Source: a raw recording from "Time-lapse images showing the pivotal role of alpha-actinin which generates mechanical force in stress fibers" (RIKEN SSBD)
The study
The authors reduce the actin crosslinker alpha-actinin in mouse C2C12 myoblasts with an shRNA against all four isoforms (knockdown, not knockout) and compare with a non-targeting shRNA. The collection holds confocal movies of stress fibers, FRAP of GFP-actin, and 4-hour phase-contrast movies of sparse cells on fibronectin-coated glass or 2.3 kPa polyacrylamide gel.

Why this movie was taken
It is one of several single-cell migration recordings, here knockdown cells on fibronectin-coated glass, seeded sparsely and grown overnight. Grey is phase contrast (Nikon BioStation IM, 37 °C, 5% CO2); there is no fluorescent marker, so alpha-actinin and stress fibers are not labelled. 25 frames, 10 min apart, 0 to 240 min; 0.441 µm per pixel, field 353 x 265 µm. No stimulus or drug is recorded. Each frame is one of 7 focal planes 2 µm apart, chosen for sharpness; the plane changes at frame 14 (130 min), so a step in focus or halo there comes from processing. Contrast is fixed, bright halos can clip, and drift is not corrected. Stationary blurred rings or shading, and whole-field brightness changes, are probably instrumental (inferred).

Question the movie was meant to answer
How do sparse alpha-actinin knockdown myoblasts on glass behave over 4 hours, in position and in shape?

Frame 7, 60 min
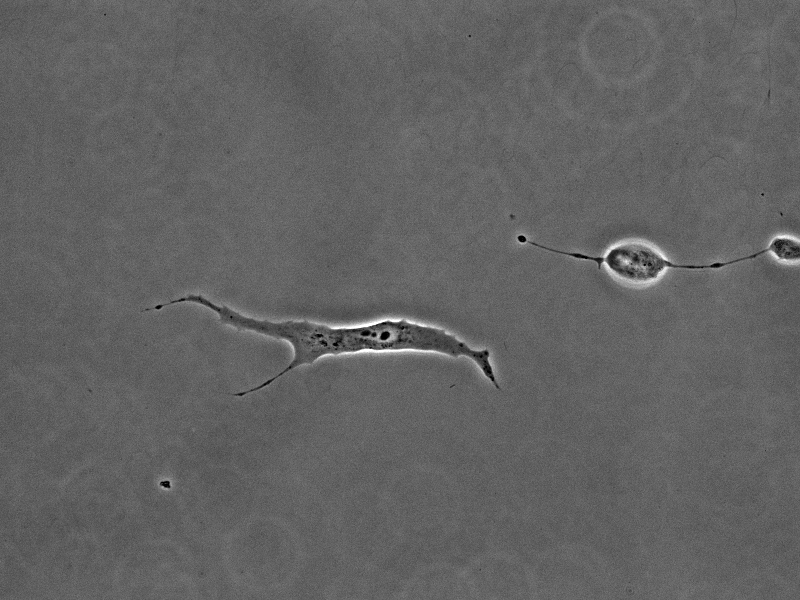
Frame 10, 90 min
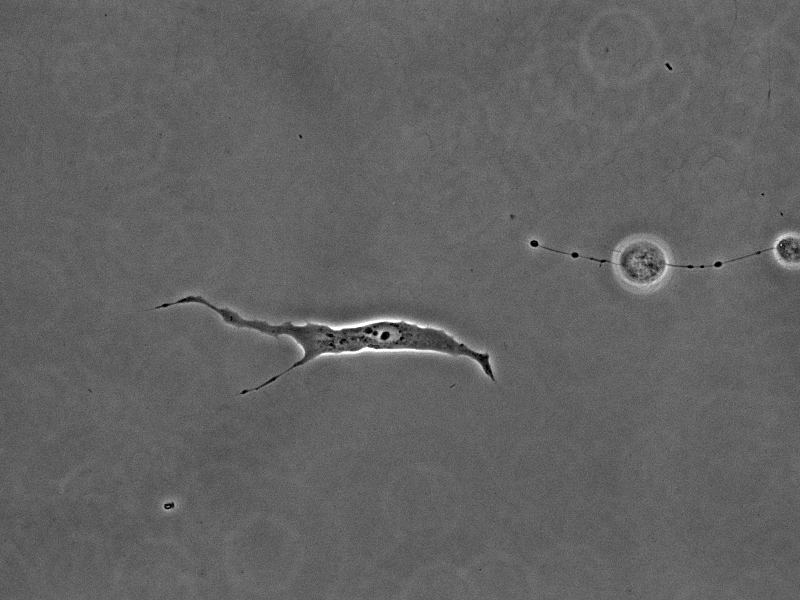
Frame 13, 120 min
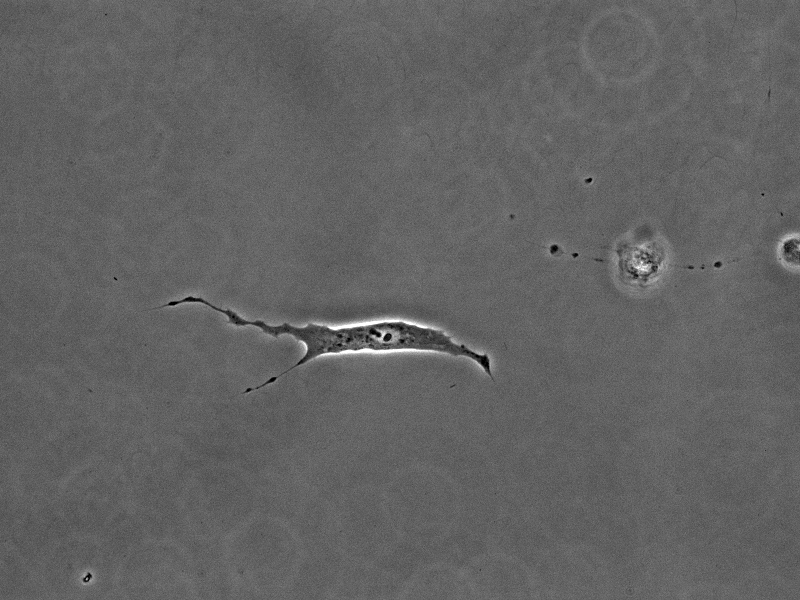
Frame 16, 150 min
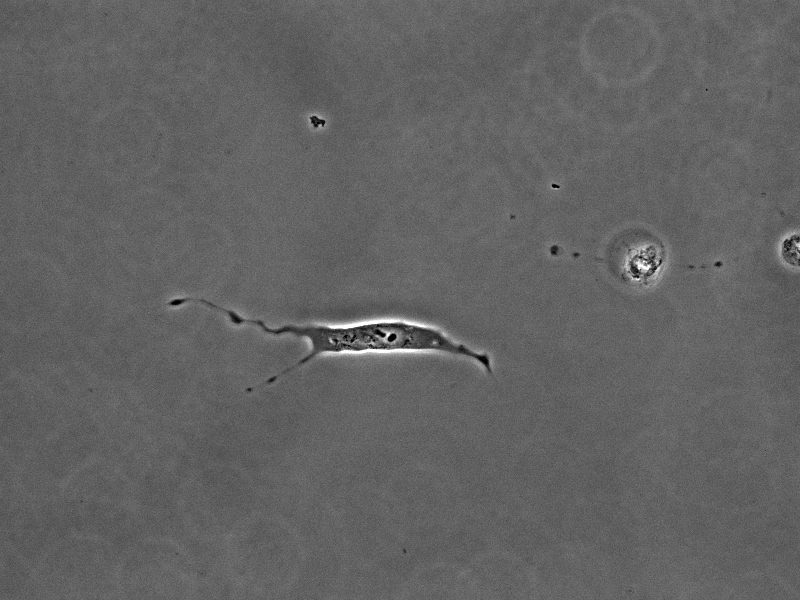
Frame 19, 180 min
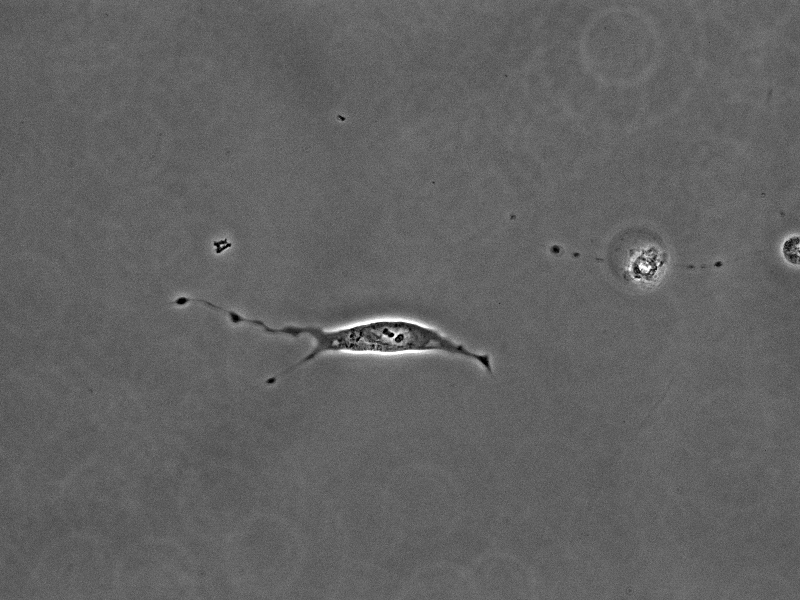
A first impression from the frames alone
An end bead slides toward the next bead inward while that bead stays put, with the pull confined to one thread segment and speeding up, in two different cells. In the second cell the far knob moves inward by roughly 2, 3 and 8 µm in successive 10 min steps from 70 to 100 min, then almost stops. The middle bead and the side spur near the body stay in place over the same period (seen; distances estimated by eye). The larger cell repeats this at 150-180 min, when its end bead creeps and then jumps onto a second bead that does not move. A body reeling in its whole tether should carry every bead along, so the shortening seems local to the outermost segment between a failing and a holding anchor. My notes read the sliding as pulling toward the body, and this weakens that reading. Membrane-tube tension, residual actomyosin in the thread, or an adhesion that fails progressively under load could each give the acceleration (inference).

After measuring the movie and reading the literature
Outer bead slides inward along a cell thread
As muscle precursor cells withdraw thin arms, the blob at the tip sometimes slides along the thread toward a second blob that barely moves (3 of 7 bead pairs checked, one of them in a control cell with no knockdown).

When a spread cell gives up a long thin arm, what is left often gathers into beads. Is the outermost bead dragged in with the whole arm, or does it close on a neighbour that stays still?

What cannot be tested comes first. There is no membrane, actin or adhesion label, no inhibitor and no cut thread, so the force and the state of each attachment are unknown. The source article was not found.

What is seen is local shortening, in 3 of 7 bead pairs examined. In the second cell the end bead moved 1.9, 3.4 and 8.3 µm in successive 10 min intervals while the middle bead shifted about 0.5 µm, outward. In the large cell the end bead moved 2.7, 1.7 and about 6 µm and merged with a bead that stayed within 1.2 µm. In a non-targeting control an end bead moved about 17 µm over frames 2-5 onto a bead that stayed within about 1 px. One further pair closed from both sides. Three did not show it: two end beads stayed in place, and in one arm an inner bead moved more than the outermost. Acceleration is clear in 1 of 3 events, from three intervals, and may be one sudden slip.

Neither knockdown nor death is required, since the control cell stayed spread. Whether either alters the frequency is untested.

The first reader's failing outer anchor is neither proved nor excluded. A fibre remains outside the moving bead in 2 of 3 events. In the control it reaches about the tip's starting place; in the second cell it is shown only on the swept path; in the large cell none is resolved. The near-stop in the second cell coincides with apparent lysis, so it is poor evidence of an anchor. A still middle bead argues against the whole arm moving as a unit, but a pinned bead could still pass on a pull from the body.

Processing is an unlikely cause. Each frame is a single plane, not a projection; the plane change at frame 14 lies outside both events; static specks show no matching jump. Averaging was used only to look for the faint fibre. The 10 min spacing does mean bead identity across a 6-8 µm step is assumed.

The best reading is ordinary retraction with pearling and coalescence (inference). Bead darkness gave no reliable support for material uptake. Moving bulges that merge with a stationary one under tension are published for vesicle tubules (PMC11900186). What is left is a small-sample case in myoblast arms.

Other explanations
1. Outer adhesion fails, inner one holds (first reader), about 30%, overlaps with the best explanation. For: the inner bead holds. Against: in the control a fibre remains to about the tip's starting place, so its attachment need not have failed. In the second cell the fibre is shown only on the swept path, and in the large cell none is resolved, so failure stays open in both named events.
2. Body reeling in the whole tether as a unit, under 5% for the three events: the inner bead does not follow. A pull from the body passed through a pinned inner bead is NOT excluded.
3. Actomyosin contraction within the outer segment, about 20%. Near-arrest at apparent lysis fits loss of either ATP or tension. Untested.
4. Requires alpha-actinin knockdown, under 5%: 1 of 3 events is in a non-targeting control. Whether knockdown changes how often it happens is untested.
5. Requires a dying cell, under 10%: the second cell lyses just after, but the control cell stays spread.
6. Drift, focus, plane choice or excerpting: under 3% for the displacement; about 40% that the ACCELERATION is only a sampling effect. Three intervals of 10 min in one cell cannot separate gradual speeding up from one sudden slip at 90-100 min.

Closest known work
Nearest opened: PMC11900186 (passages). In tubules drawn from plasma-membrane vesicles, small bulges raised by a tension jump move toward and merge with a bulge at the junction within tens of seconds; it also says retraction fibers are anchored at tips and at discrete points. Same: a bead travels along a thread and merges with one that stays. Differs: about 100 nm tubes, vesicle system, tens of seconds. Left as new: only that micron-scale beads on retracting myoblast arms can do this over tens of minutes, in 3 of 7 pairs.
PMC4490561 (passages): beaded protrusions of apoptotic monocytes and T cells; formation and shedding, no sliding onto a still bead in the passages read.
PMC11347286 (passages): authors' review, context only.
PMC7617726, PMC9950420 (abstract openings only) and PMC10165398 (abstract opening only): retraction-fiber swellings; rounding with retraction fibers.
Pearling after actin disruption is recalled only; the search did not return such a paper.

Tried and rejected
Correlation registration failed on flat background and floating debris; static specks used instead. Summed bead darkness as a volume measure rejected: it falls before it rises, and merging beads do not add up. A fibre beyond the large cell's end bead was not resolved (contrast about 2, background sd 1.3-2.7), while the same measurement finds one in the control (7-13). Upper branch of the large cell: inner bead nearly still until frame 23, then about 2 µm inward; end bead not tracked, so not counted. The control's left arm is too ruffled to score. The right-hand bead of the second cell moved about 3 µm away from its own body before the arrest, on a thread joined to another cell, so not counted. My first version said the control's inner bead was still over the whole slide; it moved about 4.6 µm inward over frames 1-2 if it is the same bead, so only frames 2-5 are used.

